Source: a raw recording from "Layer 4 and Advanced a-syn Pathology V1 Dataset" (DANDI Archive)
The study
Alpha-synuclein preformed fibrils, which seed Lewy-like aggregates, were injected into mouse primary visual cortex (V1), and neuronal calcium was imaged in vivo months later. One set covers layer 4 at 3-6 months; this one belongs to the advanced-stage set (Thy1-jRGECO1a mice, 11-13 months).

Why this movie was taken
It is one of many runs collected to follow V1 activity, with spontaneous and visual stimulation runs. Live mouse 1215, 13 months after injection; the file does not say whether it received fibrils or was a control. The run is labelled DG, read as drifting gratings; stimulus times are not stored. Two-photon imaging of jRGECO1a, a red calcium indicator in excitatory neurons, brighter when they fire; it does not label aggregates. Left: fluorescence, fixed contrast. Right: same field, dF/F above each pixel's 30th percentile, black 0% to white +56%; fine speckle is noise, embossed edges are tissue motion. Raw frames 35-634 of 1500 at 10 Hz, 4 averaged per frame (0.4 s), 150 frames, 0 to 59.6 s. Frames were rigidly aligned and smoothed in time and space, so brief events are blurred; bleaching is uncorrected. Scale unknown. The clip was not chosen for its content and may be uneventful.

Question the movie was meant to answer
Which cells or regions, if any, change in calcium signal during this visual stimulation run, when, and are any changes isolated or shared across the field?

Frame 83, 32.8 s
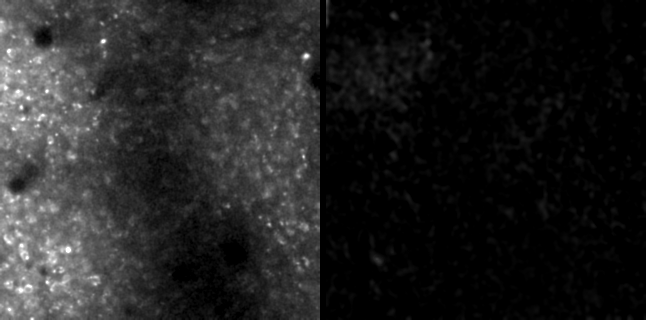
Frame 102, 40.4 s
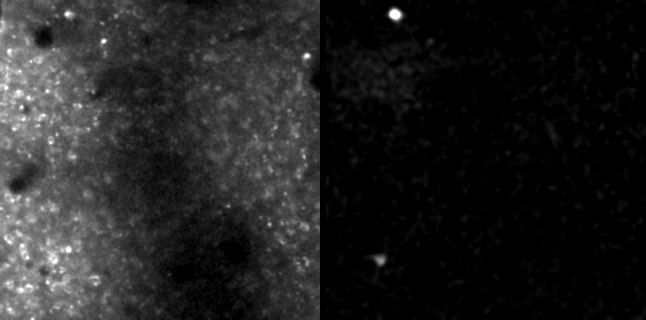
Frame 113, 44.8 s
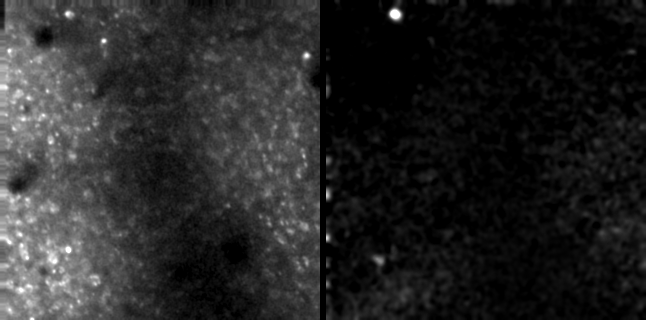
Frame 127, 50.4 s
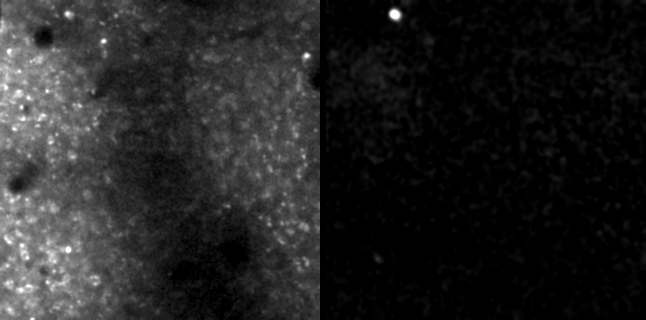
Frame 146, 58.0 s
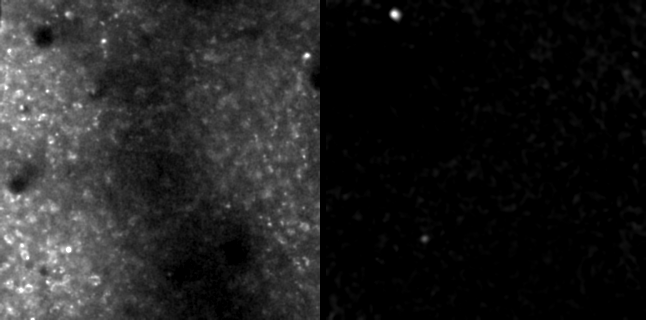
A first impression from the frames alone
One neuron or process stays at very high calcium for more than 25 s while its surroundings stay dark. Seen: the site appears at 32.8 s, passes the +56% dF/F ceiling by 34.0 s and is still clearly raised at 59.6 s. By the notes its raw peak is at least 150% above baseline, falling to about half of that by 56.4 s and then levelling off. It outlasts several on and off phases of the nearby neuropil and the displacement near 44 to 46 s, so shared input and that movement do not explain it. Known: jRGECO1a normally falls within about a second after a spike burst. Inference: sustained firing, a seizure-like or dendritic plateau state, failing calcium extrusion in an ageing or diseased cell, or injury-related calcium overload. A single example with unknown treatment cannot link it to pathology.

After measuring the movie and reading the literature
One cell-sized spot stays lit about 24 seconds
In the visual cortex of an old mouse, one cell-sized spot brightened in about two seconds and stayed above half its peak for about 24 seconds while its neighbours hardly changed; a weaker event of similar shape occurred in a second mouse, but the cause and any link to disease cannot be told from these films.

A neuron carrying this indicator should brighten when it fires and dim quickly: published half-decay in these mouse lines is 110-180 ms. One cell-sized spot here does otherwise. It is dim, with a small punctum, for 32 s, then brightens over about 2 s, stays more than double its baseline for some 15 s, and ends the clip at about half of its rise. It is above half maximum for about 24 s. What the first reader described is there, except that the spot is not close beside the vessel.

Processing did not create it. The brightest pixels are clipped, so the true peak is unknown, but 43 pixels that never clip show the same course, and averaging and smoothing blur by less than about 2 s. Focus change is unlikely: at onset 25 of 25 neighbouring spots stay within -5.0% to +2.5% while this one rises 164%, and the surrounding image and the spot's position hold still. There is no static channel to close the matter.

The large rise is local: nothing else in the field changes by more than a twentieth as much. The small fluctuations riding on it are a different matter. They partly follow the field (r = 0.24-0.68) and are no larger than in many matched control spots (29 of 73 as large). My earlier tests suggesting spike-like, independent ripple were contaminated by the onset step and are withdrawn. Whether the gratings modulate it is undecided.

One of five other movies holds a parallel. In mouse 1235 a spot brightens within about 2 s at 22 s, reaches +36% in unclipped pixels, stays above half for about 21 s, and 61 of 61 neighbours stay within 5%. Its ripple does exceed all 97 controls. So 2 of 6 one-minute clips hold such an event, with treatment unknown for both mice. Weaker slow sites of 5-15 s also occur in the main movie.

Ordinary indicator decay cannot hold such a plateau, so calcium probably stayed high. Continued entry through sustained firing is my leading reading at about 45%, an inference. Poor clearance or injury (about 25%) and a slow event in another cell type (about 15%) remain open. Nothing here bears on alpha-synuclein.

The nearest work I opened is hippocampal CA3, where prolonged events last 2-3 s and reflect spike trains; fibril-seeded cortex showed unchanged transient decay. What remains new is the length, about ten times longer, in one strong and one weaker case. No source paper was found, and the search was small. Full 10 Hz recordings and treatment labels would be the next step.

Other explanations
1. Failed calcium clearance or injury-related overload (about 25%).
For: near-flat top, large amplitude, no excess ripple in this event, old animal.
Against: declines to about half of the rise within 25 s; no visible swelling or breaking up.

2. Slow calcium rise in a non-neuronal or ectopically labelled cell (about 15%; general knowledge).
For: slow rise and fall, compact body without a visible dendrite.
Against: Thy1 line; not on the visible vessel wall.

3. Indicator photophysics, lysosomal deposit or laser damage (about 7%).
For: lysosomal accumulation is reported in this line, and a dim punctum sat there before onset.
Against: other puncta stay steady at onset; a deposit alone should not double and then fade.

4. Bright object entering focus, or a drifting cell (about 5%).
For: no static reference channel or z-stack.
Against: neighbours, local image and centroid are stable.

5. Display or processing artefact (about 3%).
Against: seen in never-clipped left-panel pixels, so not made by the percentile baseline or the ceiling. Averaging four frames and smoothing over neighbouring frames (under about 2 s in all) cannot stretch a brief event to 24 s.

Link to alpha-synuclein: not testable; treatment is unstated for both mice.

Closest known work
Nearest: PMC8387150 (opened by keyword). R-CaMP1.07 in mouse hippocampal CA3; large prolonged single-cell calcium events in awake mice; transient FWHM 2.3 +/- 2.1 s; estimated trains of more than 30 spikes over 3 s. Same: single cells, red indicator, prolonged high calcium. Differs: hippocampus, about ten times shorter.

- PMC8643497 (opened by keyword): mouse cortex nine months after striatal fibril seeding; larger transients, unchanged decay; cites slower decay in mice overexpressing human alpha-synuclein. Differs: averaged isolated transients, no plateau in passages read.
- PMC6181368 (opened by keyword): Thy1-jRGECO1a in V1, half-decay 110-180 ms, lysosomal accumulation. Sets the indicator limit.
- PMC7195480 (opened by keyword): mitochondrial calcium overload and neuron death in amyloid mice. Differs: different compartment, hours to days.
- PMC8651654 (opened by keyword): aberrantly active neurons in awake amyloid mice over weeks. No long plateaus in passages read.
- PMC11232372 (not opened; abstract): calcium-loaded neurons after slicing trauma. Bears only on the injury rival.

Left as new: a local event of about 24 s in aged V1, seen once, with one weaker parallel.

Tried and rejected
- Focus change, drift, the 44-46 s displacement and clipping as causes: rejected.
- Excess ripple as proof of firing: withdrawn for this event. Checks used a high-pass filter that leaked the onset step into the window; a check repeats it with within-window trend removal.
- 'Ripple independent of neuropil' (r = -0.03): withdrawn; see a check.
- 'No 4 s grating rhythm': withdrawn as undecided; see a check. Clear 4.0 s rhythm exists in two cells of rec_16238444.
- Dendrite lighting up: nothing convincing.
- Same cell in other runs of mouse 1215: best correlation 0.34, against 0.91-0.99 for the self-control.
- Other slow sites in this movie, not counted as repeats: (132,107) decays from the first frame with the field-wide early fall; (260,55) makes repeated steps; (140,304) mixes with background decline; (238,98) is weak.
- rec_16238698 (257,39): weak late rise, possibly drift; not counted.
- In rec_16238444 some listed sites last 4-5.6 s; in 572 and 503 the strongest last about 1-3 s.

